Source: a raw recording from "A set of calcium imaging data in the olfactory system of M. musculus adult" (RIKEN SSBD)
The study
In vivo two-photon GCaMP imaging at several levels of the olfactory system (sensory neurons, their axon terminals in glomeruli, mitral/tufted cells), comparing activity during nasal airflow and during odors at several dilutions.

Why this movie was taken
It is one trial of an odor series, not chosen for what it shows. A living, tracheotomized mouse receives triethylamine 1:100 (dilution inferred from the file name) under artificial sniffing, one cycle per 0.6 s (inferred). GCaMP3 reports calcium in mitral/tufted cells (dendrites in glomeruli, inferred). Both panels show the same 509 x 509 µm field, 1.99 µm per pixel. Left: fluorescence in gray. Right: dF/F against the mean of 48-53 s: black no change, red to yellow to white increase, blue to cyan decrease. 88 frames, 0.429 s apart, 3-frame running mean, cover 39.9-77.3 s of an 81 s recording. Stimulus times are not recorded; onset near 55 s is inferred from other sampled trials of the series, and the end is unknown. There is no motion or bleaching correction. Single sniffs cannot be resolved, and fast flicker or banding may be aliasing.

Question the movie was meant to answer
Does calcium signal in this field change around the presumed odor period, and if so where, in which direction and for how long?

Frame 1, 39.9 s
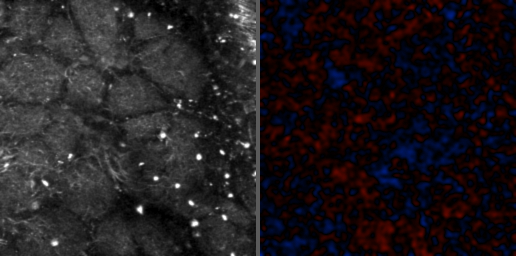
This is the glomerular layer of the olfactory bulb, where mitral and tufted cells receive their input. Each sends a primary dendrite that branches into a tuft inside a glomerulus. There, axons of sensory neurons expressing one receptor type release glutamate onto it, while local interneurons inhibit both sides of the synapse. GCaMP3 in the tufts shows the glomeruli as rounded, packed domains, with dark seams between them where unlabelled periglomerular cell bodies probably lie. The fine strands crossing some borders are probably mitral/tufted processes. The compact bright spots could be strongly filled structures or autofluorescent deposits; one frame cannot tell.

Triethylamine, a volatile amine, should excite the glomeruli whose receptors bind it, and inhibition may lower calcium in others. Artificial sniffing keeps air moving through the nose, and in other work airflow alone drives some sensory neurons mechanically, so this baseline is probably a ventilated, active state rather than silence.

About 15 s before the presumed odor, the tufts sit close to their later reference level. Most of the field shows only fine-grained positive and negative noise. A few weak, broader patches lie below reference near the centre and above it in some lower glomeruli, which may be slow spontaneous fluctuation, though slight tissue drift could produce the same pattern. No glomerulus is clearly activated.

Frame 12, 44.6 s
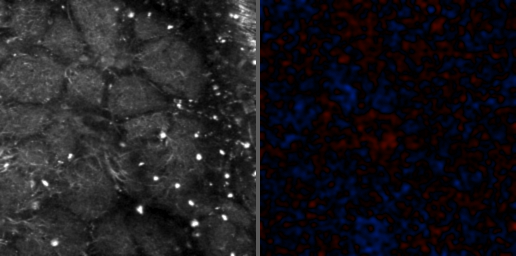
Before the presumed odor, the tufts around the centre of the field pass through a brief, weak calcium rise and then relax. This territory lay slightly below reference at first. By 40.8 s it is faintly but coherently raised, and it stays so until about 42.5 s, reaching about 7% above reference at 42.0 s. Most of the rise is gone by 42.9 s, and only a trace remains now.

The raised area begins along the seam beneath the central glomerulus, which itself stays near reference, and runs across the neighbouring domains below it toward the dim margin. A glomerulus near the lower edge meanwhile slips slightly below reference. Shared excitation could produce this, such as bursts of external tufted cells spreading through local circuits, or airflow-driven input; this is a guess. Aliased sniff rhythm or a small focal shift could also contribute.

Since no odor is presumed present, this sets the size of the background fluctuation: a later response should be stronger, longer or better confined to glomeruli to stand out.

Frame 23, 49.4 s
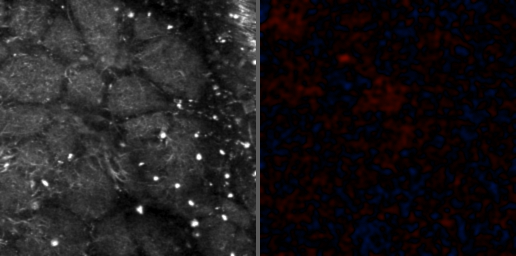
The tufts keep fluctuating without presumed odor, and one territory swings both ways. At 45.5 s calcium rises across several adjoining glomeruli, from just below the central one toward the dim margin, over the same ground as the earlier bout but more weakly (about 5% against 7%) and over a smaller area. Most of this is gone by 46.3 s. By 47.6 s much of the same territory is below reference, and it returns close to it by 49.4 s.

Because the rise crosses glomerular borders, shared drive or network bursting explains it better than input through one receptor type. The dip could be inhibition from periglomerular or granule cells, or just a lull in firing; a small focal shift remains possible.

Other tufts follow their own timing: a corner glomerulus is raised at 47.6 s and again now, and the central glomerulus is now faintly raised largely within its own borders. So confinement alone will not identify an odor response, and the background includes dips as well as rises.

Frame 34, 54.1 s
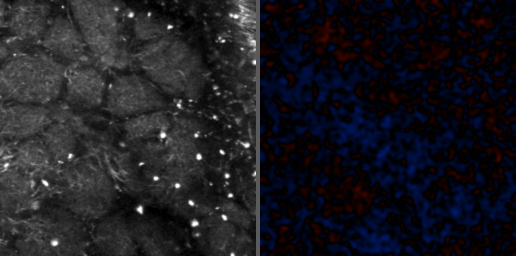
Just before the presumed odor, the tufts swing together from a weak rise into a longer, widespread lull. The central glomerulus loses its rise by 50.2 s, while the territory below it becomes raised and its upper-row neighbour rises briefly within its own borders at 50.6 s. The rise is broad and patchy at 51.1 s, but by 51.9 s much of the field is below reference. The dip spreads at 52.4 s and is deepest below the central glomerulus around 53.7 s, only about 4% down. Upper glomeruli have since recovered, some slightly raised, while a band through the centre toward the lower margin stays low.

A shared drop in excitatory drive, or lateral inhibition, could produce this; focal drift remains possible. The reference window itself spans both the rise and the start of the dip, so neither is measured against a quiet level. The corner glomerulus still keeps its own timing, dipping and recovering sooner. A compact body beneath the upper glomeruli swings from 12% above reference at 49.4 s to 12% below at 52.4 s and is rising again now, repeating a cycle it has followed every 4-5 s since the start. It may be a rhythmically active external tufted cell, though sniff or heartbeat aliasing cannot be excluded.

The dip precedes the presumed odor by about 3 s, so it is probably ongoing activity. Any early rise could partly be rebound from this trough.

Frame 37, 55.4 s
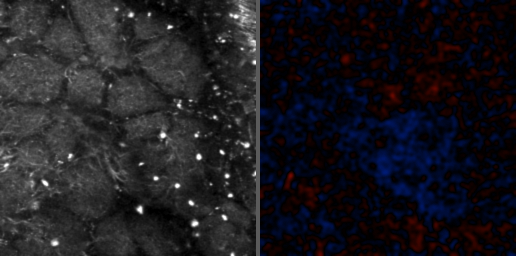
Around the presumed odor onset, the tufts split into two opposed groups. Below the central glomerulus, calcium partly recovers at 54.5 s, then falls again by 54.9 s into a broader, more continuous depression that still holds at 55.4 s and reaches toward the lower margin. Meanwhile, parts of the central glomerulus and its upper neighbour rise faintly, and patches near the lower edge go from lowered to slightly raised. The upper limit of the depression roughly follows the seam beneath the central glomerulus, which argues for local circuitry over uniform dimming, though tilted focal drift could still contribute.

Reduced excitatory drive or periglomerular and granule-cell inhibition could lower this territory; odor-driven lateral inhibition is possible but unproven. The same area dipped before, the renewed fall starts about when odor is presumed to begin, and the running mean blurs that timing. No glomerulus yet shows excitation clearly beyond background, so persistence will be the test.

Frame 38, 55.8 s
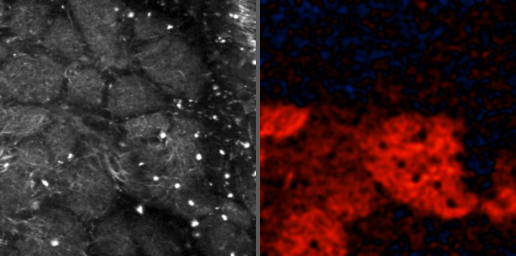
The tufts below the central glomerulus switch within one frame from lowered to strongly raised calcium, the first response clearly beyond background. A glomerulus at the opposite edge, another in the lower corner and a small one near the dim margin rise too, with weaker activation between them. The glomeruli above the seam, including the central one, stay near reference, their faint rises gone.

Triethylamine has probably reached sensory neurons whose axons converge here; their glutamate depolarizes the tufts, and calcium enters through voltage-gated channels and NMDA receptors. At 1:100, several receptor types may be recruited, and external tufted cells may amplify the input. Sharp glomerular borders and brightening fibres that stay in place argue against focal drift, and the rise is too large for simple rebound from the trough. The running mean blurs onset.

The preceding dip now looks more like ongoing activity than lasting odor inhibition. The compact bright spots stay unchanged inside active tufts, favouring autofluorescent deposits, though saturated pixels would look the same.

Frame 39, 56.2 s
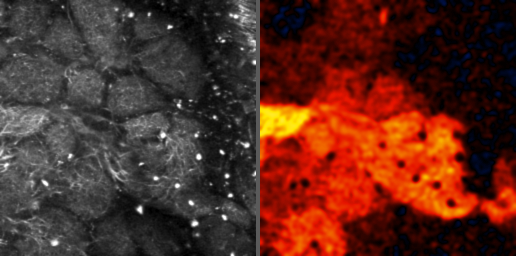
The tuft response strengthens and recruits neighbours within one frame. The edge glomerulus, level with the large domain below the central glomerulus at 55.8 s, now exceeds it, so its tufts probably receive the strongest drive or lack saturation. Tufts between the early responders rise from weak to strong, including a small rounded glomerulus beside the edge one. Strands along the seam brighten too, as expected if active mitral/tufted processes cross there.

Above the seam, the central glomerulus and its neighbour have left reference, but only weakly, and the large glomerulus bordering the edge one barely responds. At 1:100, lower-affinity receptors may add input, and external tufted cells or gap junctions may spread excitation; scattered or out-of-focus fluorescence could explain part of the weakest rise. A narrow, upright structure in the dark gap beside the upper glomeruli, quiet until now, jumps well above its surroundings, as a tufted cell body or thick process would. It is not the rhythmic body seen before the odor, which stays near reference. The dim margin stays near reference, arguing against field-wide brightening.

The running mean and GCaMP3's slow rise blur the order, so later recruitment may simply be weaker activation crossing visibility.

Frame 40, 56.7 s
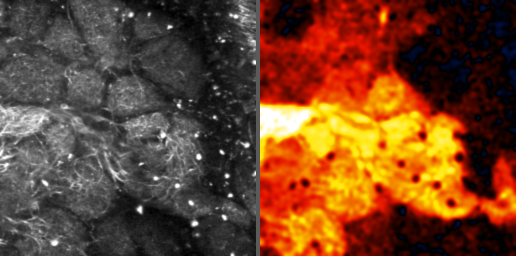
The tuft response keeps growing, and the central glomerulus now joins it strongly. A weak rise at 56.2 s has become strong activation that ends at its own borders, with a less active seam separating it from the domain below. This favours real tuft activity over scattered light from below, probably from its own, weaker or later sensory input, though lateral excitation could add to it.

The edge glomerulus still leads and now exceeds the display scale, so its peak cannot be judged. Below the seam, the neighbouring tufts and crossing strands also climb steeply. Distinct strands with quieter gaps between them suggest calcium in mitral/tufted processes, possibly entering during backpropagating spikes.

Upper glomeruli rise moderately and unevenly, while the large one bordering the edge glomerulus lags despite touching the strongest responder. Proximity alone therefore does not set response size; receptor tuning or local inhibition probably does. The dim margin and the glomeruli near the lower edge's centre stay close to reference. Drive still outpaces calcium clearance, although GCaMP3's slow kinetics and the running mean stretch the rise.

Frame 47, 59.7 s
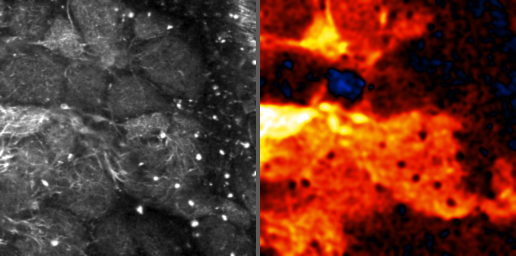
The tufts pass from shared excitation into glomerulus-specific fates. Below the seam, calcium peaks around 57.1-57.5 s, then falls quickly: the domain below the central glomerulus drops from about 70% above reference to 38% by 59.7 s, while the edge glomerulus still exceeds the scale in places. This could be receptor adaptation, synaptic depression or feedback inhibition; odor offset is unknown.

Above the seam, a small upper glomerulus rises later. It is already climbing at 56.7 s, reaches half its height about 0.8 s after the tufts below the seam, peaks at 58.4 s and has now begun to decline. The central glomerulus is only transiently active, falling from 58.0 s nearly to reference. Its neighbour loses its moderate rise from 57.5 s, slips below reference around 58.8 s and stays there; the large glomerulus bordering the edge one falls toward reference, with patches below it.

These drops respect glomerular borders beside active tufts, so focal drift or simple calcium clearance fits poorly. Periglomerular or short-axon cell inhibition could truncate early excitation there, but the sensory input itself may fall: in other work, suppressed mitral/tufted calcium was nearly always accompanied by reduced glutamate release onto the same tufts (PMC8059884).

Oval bodies along the seam, probably tufted cell somata, outlast the surrounding tufts' peak.

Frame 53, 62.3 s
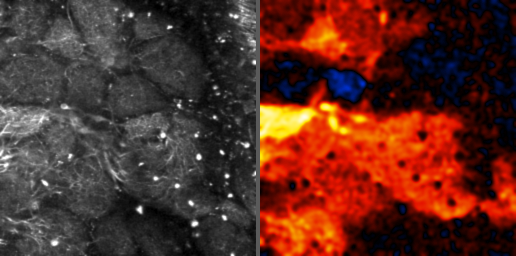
The tufts keep their divided pattern while excitation wanes more slowly. Calcium in the edge glomerulus falls back within the display scale but remains the highest among the glomeruli. The domain below the seam loses little after its first fast fall, while the small upper glomerulus drops to about half its peak; both stay well raised. Over 6 s after the rise, a fall this gradual is much slower than GCaMP3's own decay, so sensory drive probably persists while receptors adapt, synapses depress or feedback inhibition builds. Slow odor washout would look similar. The seam somata still outlast nearby tufts, perhaps because cell bodies clear calcium more slowly.

Suppression deepens in the central glomerulus's neighbour, to about 8% below reference. The large glomerulus bordering the edge one only settles to its reference level, with low patches from about 60.5 s. This stability beside fading tufts suggests maintained inhibition or reduced excitatory drive. The central glomerulus settles near reference. From 61.4 s, a drop of only about 2% appears in the large upper glomerulus, while most of the dim margin beside it stays at or slightly above reference; bleaching, blood-flow change or slight drift could contribute to so small a change.

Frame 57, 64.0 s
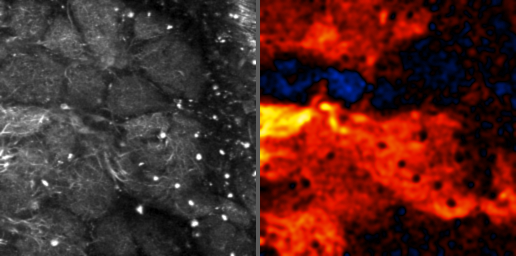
The tufts keep their two opposed states while excitation wanes unevenly. The central glomerulus, once strongly excited, now lies within 1% of reference, no further from it than before the odor. Its neighbour stays clearly low, and the large glomerulus bordering the edge one slips slightly below reference over more than half its area. Glomeruli that shared the early excitation have therefore settled at different levels. Periglomerular or short-axon cell inhibition could set these levels, though reduced excitatory drive would look the same.

Calcium in the edge glomerulus still leads. The small upper and lower-corner glomeruli decline, as does a domain nearer the lower edge, while the adjoining diagonal territory dips around 63.1 s, partly recovers and stays raised. Different rates side by side suggest glomerulus-specific adaptation or inhibition, with sensory drive probably continuing.

Near the dim margin, a small upper glomerulus becomes slightly more active as the large one below it stays low. Bleaching alone would not produce that contrast, so local circuitry gains some weight there, although slight drift remains possible.

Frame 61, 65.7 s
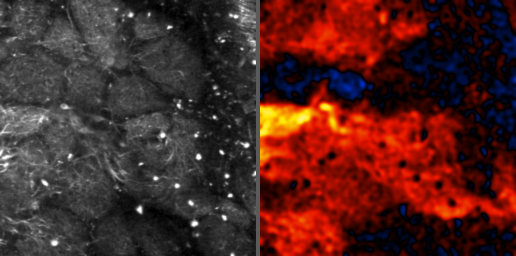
The tufts' excitation keeps running down slowly, while suppression holds in the inhibited group. The central glomerulus stays within background range of reference, slightly above it at 65.7 s, so it is neither clearly excited nor clearly suppressed. Its neighbour stays clearly lowered, though over a slightly smaller area, and the large glomerulus bordering the edge one becomes patchier. Small movements of this size occur before odor too, so they need no change in inhibition; passing shifts in excitatory drive fit as well.

Below the seam, a small focus of tufts brightens modestly around 64.8-65.3 s and then fades with its surroundings, perhaps a local burst on top of declining sensory drive. The small upper glomerulus also weakens. The edge glomerulus still leads, and the seam somata barely change, again outlasting nearby tufts.

Scattered weak drops appear along the dim margin and in the glomeruli near the lower edge's centre, though neither area falls as a whole. Slight drift may contribute there.

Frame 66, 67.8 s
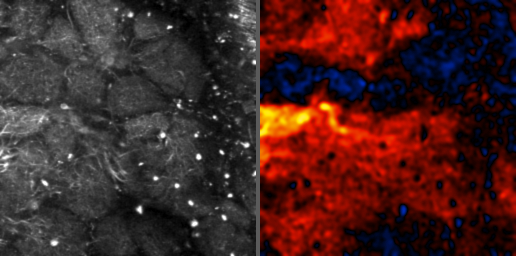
The tufts nearest the lower edge lose much of their excitation in one step. They hold steady through 67.0 s and dim only slightly by 67.4 s. By 67.8 s calcium has fallen by about half in the strip next to the dim margin, the small glomerulus beyond it and the lower-corner glomerulus. A drop this quick fits firing that suddenly slackens while GCaMP3 clears, rather than slow adaptation.

The domain below the central glomerulus, the edge glomerulus and the seam somata fall only slightly. The difference may be regional, through a local lull or input that ends earlier in these glomeruli. It may also be timing: if each sweep starts at the upper edge, these tufts are imaged last, so drive that ended partway through one sweep would show in them first. Abrupt odor removal therefore stays possible; focal drift fits poorly.

Suppression above the seam changes little. The large upper glomerulus becomes more continuously lowered, by about 4%, and the large one bordering the edge glomerulus slips slightly lower, while the central glomerulus remains within background range. The neighbour stays low.

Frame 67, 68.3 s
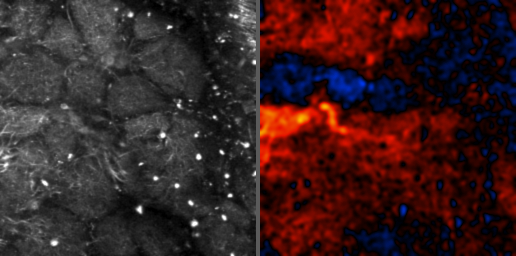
The tufts' loss of excitation is no longer confined to the lower edge, as calcium also falls across the diagonal territory, in the edge glomerulus and, less steeply, in the seam somata. A shared fall in sensory drive, perhaps odor offset, now fits better than a local lull, with scan timing, the running mean and GCaMP3 decay staggering the decline. The curved seam structure stands out more as its surroundings fade, with a raised strand joining its oval bodies, probably a soma and process clearing calcium slowly.

Suppression doubles in the central glomerulus's neighbour, to about 11% below reference, and now fills most of the central glomerulus too. If active tufts alone drove that inhibition, it should ease as they quiet, so withdrawn excitation or lagging inhibition probably contributes; loss of scattered light from the fading tufts could also unmask it. The large upper glomerulus instead drifts patchily back toward reference, while the small upper glomeruli stay raised with only modest dimming. Uniform dimming therefore fits poorly, though slight focal drift could still add to the pattern.

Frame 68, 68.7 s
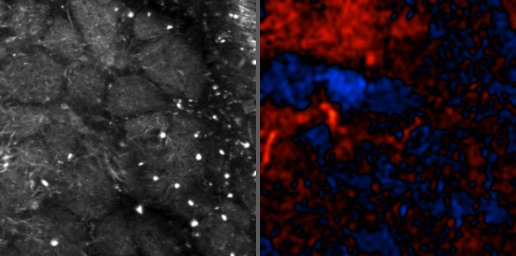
The tufts below the seam now lose their excitation together, and most of this territory reaches or crosses reference within one frame. The edge glomerulus, the strongest responder, drops to a weak rise, and the small rounded one beside it dips below reference. After twelve seconds of rundown, a collapse shared by all these glomeruli at a rate close to calcium clearance suggests that firing nearly stopped. Odor offset is therefore more likely than a local network lull, although the stimulus time remains unrecorded.

The seam somata and their joining process dim but stay raised, and a straight strand by the edge glomerulus now stands out. Thicker dendrites and cell bodies probably clear calcium more slowly than fine tufts.

The upper glomeruli respond differently. The corner and elongated ones hold their activity, while the small upper glomerulus, which rose late, also declines but less steeply, perhaps through slower odor clearance or a more sensitive receptor. Suppression deepens further as excitation ends: the central glomerulus's neighbour reaches about 15% below reference, and the central one about 5%. Inhibition or lost drive there does not need strong ongoing tuft activity below the seam, and scattered light from that activity may earlier have hidden part of the drop.

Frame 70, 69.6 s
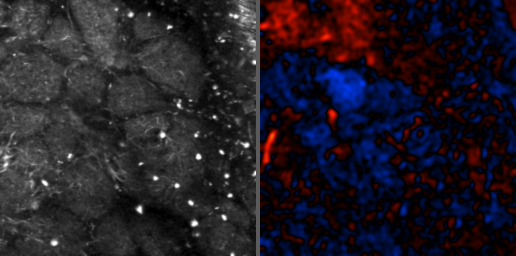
The tufts below the seam pass from lost excitation into a weak undershoot. The edge glomerulus's remaining rise fades to scattered traces by 69.1 s, and by 69.6 s a patchy drop joins the small rounded glomerulus to the territory under the central one. Their ventilated baseline firing is probably reduced, by lingering inhibition, afterhyperpolarization or adapted sensory neurons. In the rounded glomerulus the drop, about 8%, exceeds its pre-odor lulls; elsewhere it is little clearer than those lulls, so background fluctuation or slight drift could also explain it.

One seam body and most of the joining strand fade, leaving a single compact soma raised. The straight strand by the edge glomerulus and a forked one below the central glomerulus also persist, consistent with slow clearance in thicker processes, though small displacement could mimic this.

The corner and elongated upper glomeruli stay active, but the small upper glomerulus keeps fading, to about 10%, and the small one near the dim margin reaches reference. The central glomerulus's neighbour is at its lowest, about 17% below reference and nearly a second after the collapse, so its suppression is strongest when the excitation has gone. Recovery is therefore glomerulus-specific, even if odor ended for all.

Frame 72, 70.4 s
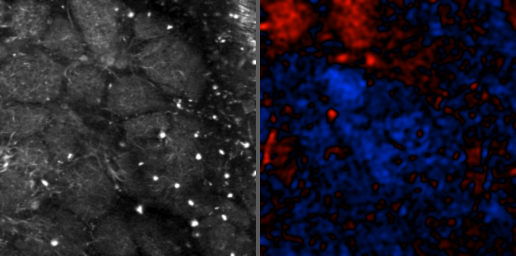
The tufts below the seam sink further into the undershoot, which by 70.4 s becomes more continuous beneath the central glomerulus and down the diagonal territory, at 6-8% below reference and somewhat deeper than the pre-odor lulls. Residual calcium probably masked part of this drop: as it clears, reduced ventilated firing is exposed, through adapted sensory neurons, afterhyperpolarization or lingering inhibition. The same territory dipped before odor, so an ongoing lull may contribute, and bleaching may add to the diffuse lowering nearer the lower margin.

The forked strand fades progressively to a fragment, as slow clearance predicts, while the seam soma shrinks to a compact spot and the edge strand weakens. A faint patch of raised calcium lingers beside that strand.

Above, the small upper glomerulus, which lies between the corner and elongated ones and had been the strongest upper responder, returns to reference by 70.4 s, leaving those two raised within their own borders. Of two oval bodies beneath the elongated glomerulus, probably tufted somata, one stays raised. The other is the body that cycled before odor, and it rises anew from 68.7 s to about 24% at 70.0 s. The central glomerulus's neighbour remains deepest below reference, so opposite states still coexist across narrow borders.

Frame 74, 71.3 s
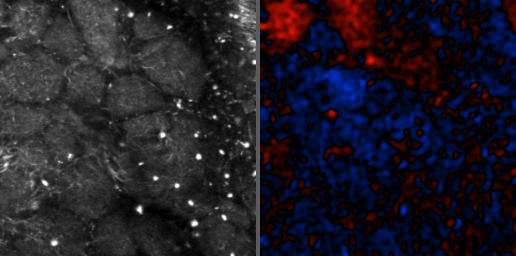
The tufts in the diagonal territory begin to recover from their undershoot. By 70.9 s its continuous drop breaks up and small areas toward the lower margin edge above reference, holding at 71.3 s. A return this soon suggests that ventilated firing is resuming as inhibition, afterhyperpolarization or receptor adaptation wears off. It also weakens bleaching as the cause there, though the swing is no larger than those before odor.

Above, the corner and elongated glomeruli stay active while the small upper glomerulus between them slips to about 4% below reference, so the former strongest upper responder now undershoots and its neighbours' activity does not keep it raised. The large upper glomerulus, suppressed during the response, is now weakly raised, perhaps by rebound or ongoing activity. The central glomerulus's neighbour remains lowest but patchier.

One oval body beneath the elongated glomerulus fades steeply, from 23% to 8%, while the other persists. They are probably separate cells, and the fading one swung as steeply before odor, so its fall need not follow from odor offset. The edge strand also fades, but the forked fragment slightly lengthens, so slow clearance alone no longer explains it; slight displacement may contribute.

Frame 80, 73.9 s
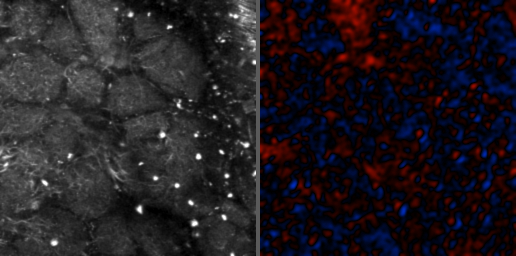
The tufts converge on their pre-odor level, from above and below. The central glomerulus's neighbour, the longest suppressed, recovers gradually and loses its coherent drop by about 73.0 s. That is roughly four seconds after excitation collapsed below the seam, so its inhibition probably outlasted the drive and then wore off as ventilated firing resumed; slow re-equilibration of airflow-driven input could look the same. The corner glomerulus meanwhile falls from clear activity to weak patches, mostly by 72.6 s, while the elongated one declines less, so their late activity does not end as a unit. Opposite movements across narrow borders argue against bleaching or uniform drift.

The seam soma fades steadily, as slow calcium clearance predicts. Beneath the elongated glomerulus, the oval body that had faded brightens again by 73.9 s, about 4 s after its last peak. Because it cycled every 4-5 s before odor, this is probably its own ongoing rhythm, nearly unaltered, rather than residual odor calcium.

The tufts beside the edge glomerulus and in the diagonal territory show small patchy rises, and the large upper glomerulus loses its weak one. These swings are within the pre-odor background.

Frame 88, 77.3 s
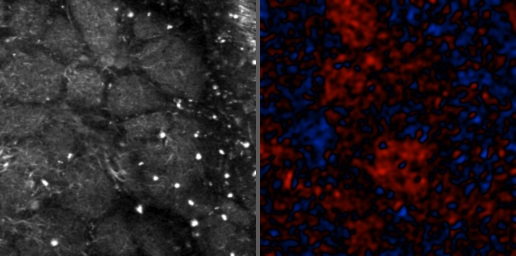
The tufts return to spontaneous fluctuation around their pre-odor level. Below the seam they slip into a weak, patchy lull at 74.3-76.0 s, then switch by 77.3 s to a coherent rise of about 5% in one territory below the central glomerulus, while the small rounded glomerulus beside the edge one, still not back to reference, sinks further below it. With no known second stimulus, shared bursts of external tufted cells or airflow-driven input probably resume here, as in the swings before odor; slight focal shift could contribute.

Above the seam, calcium rises weakly across several glomeruli from about 75.6 s. By 77.3 s the rise is clearest in the central glomerulus's neighbour, so the most suppressed tufts can become active again; rebound or ordinary drive would both fit.

The elongated glomerulus stays raised almost nine seconds after the collapse, whereas the corner one has quieted. Lingering input or altered excitability could sustain it, though slow drift remains possible. Beneath it one oval body stays clearly raised, while the other falls to reference around 75.1 s and is rising again by 77.3 s, in step with its earlier rhythm.

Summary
In the glomerular layer, sensory axons of one receptor type excite mitral/tufted dendritic tufts within each glomerulus, while interneurons inhibit them and link neighbouring glomeruli. GCaMP3 reports the resulting calcium.

From 39.9 to 55.4 s, the ventilated tufts fluctuate weakly, mostly by less than 8%, in swings that cross glomerular borders. At 55.8 s calcium jumps below the seam, and the response spreads and strengthens to a peak near 57.1 s. The central glomerulus joins, then returns nearly to reference by 59.7 s. Its neighbour falls clearly below reference, and the large glomerulus bordering the edge one falls to or slightly below it, through interglomerular inhibition or lost sensory input. A small upper glomerulus becomes active slightly later.

Excitation below the seam falls quickly by nearly half, then wanes slowly, probably through receptor adaptation, synaptic depression or inhibition acting on continuing sensory drive. It collapses between 67.8 and 68.7 s, which odor offset explains best. As it ends, suppression above the seam deepens, to about 17% in the central glomerulus's neighbour at 69.1-69.6 s. An undershoot below the seam is deepest at 70.4 s, suppression above it loosens by about 73 s, and by 77.3 s most tufts are fluctuating again, although the elongated upper glomerulus stays raised.

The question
Calcium changes clearly, and in both directions. Tufts below the seam rise from 55.8 s and stay raised for about 12-13 s, strongest in the edge glomerulus (64.0 s). Suppression is clear in the central glomerulus's neighbour from about 58.8-59.7 s, is deepest just after the collapse, and loses coherence by about 73.0 s. The central glomerulus itself falls clearly below reference only from 68.3 s. The corner and elongated upper glomeruli remain active after the collapse; the small upper one returns to reference by 70.4 s. The pre-odor frames show only weaker swings.

A second triethylamine trial in the same field repeats the main pattern: a rise below the seam from 54.9 s, collapse near 67.4-68.3 s, and suppression of the same neighbour that is deepest after the collapse. The glomerular amplitudes differ between the two.

The movie therefore answers where and in which direction clearly, and how long only partly. Attribution to triethylamine is also partial: stimulus times are unrecorded and there is no blank trial. Lateral drift stays below about 1 µm, but focal drift or bleaching still limits weak changes, including the late ones at 77.3 s.

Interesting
1. The central glomerulus and its neighbour are excited briefly and then quieted beside active tufts, and the neighbour is most suppressed after those tufts fall silent. This could be delayed interglomerular inhibition, or loss of sensory input; in other work, suppressed mitral/tufted calcium was nearly always accompanied by reduced glutamate release (PMC8059884). Loss of scattered light from active tufts may exaggerate the late deepening. I am confident of the sequence, but not of inhibition. Imaging sensory terminals alongside tufts, with local GABA receptor block and airflow pauses, could separate these.

2. The small upper glomerulus reaches half its height about 0.8 s after the domain below the central glomerulus, a lag that recurs in the second trial, and it also fades later. Receptor sensitivity, odor access or circuit dynamics could differ. The lag is only about two frames and blurred by the running mean; the cause is unknown. Faster imaging with recorded odor concentration, repeated dilutions and terminal imaging would test it.

3. One oval body beneath the elongated glomerulus cycles every 4-5 s before odor and resumes afterwards at about 4 s, while its surroundings do not. It also fluctuates slowly in the second trial. It may be a rhythmically active tufted cell; aliasing of sniffing or heartbeat is not excluded. Nearby seam somata instead outlast the tufts, one fading over several seconds as slow somatic calcium clearance predicts. Faster motion-corrected imaging with somatic recording would distinguish rhythm, clearance and artefact.

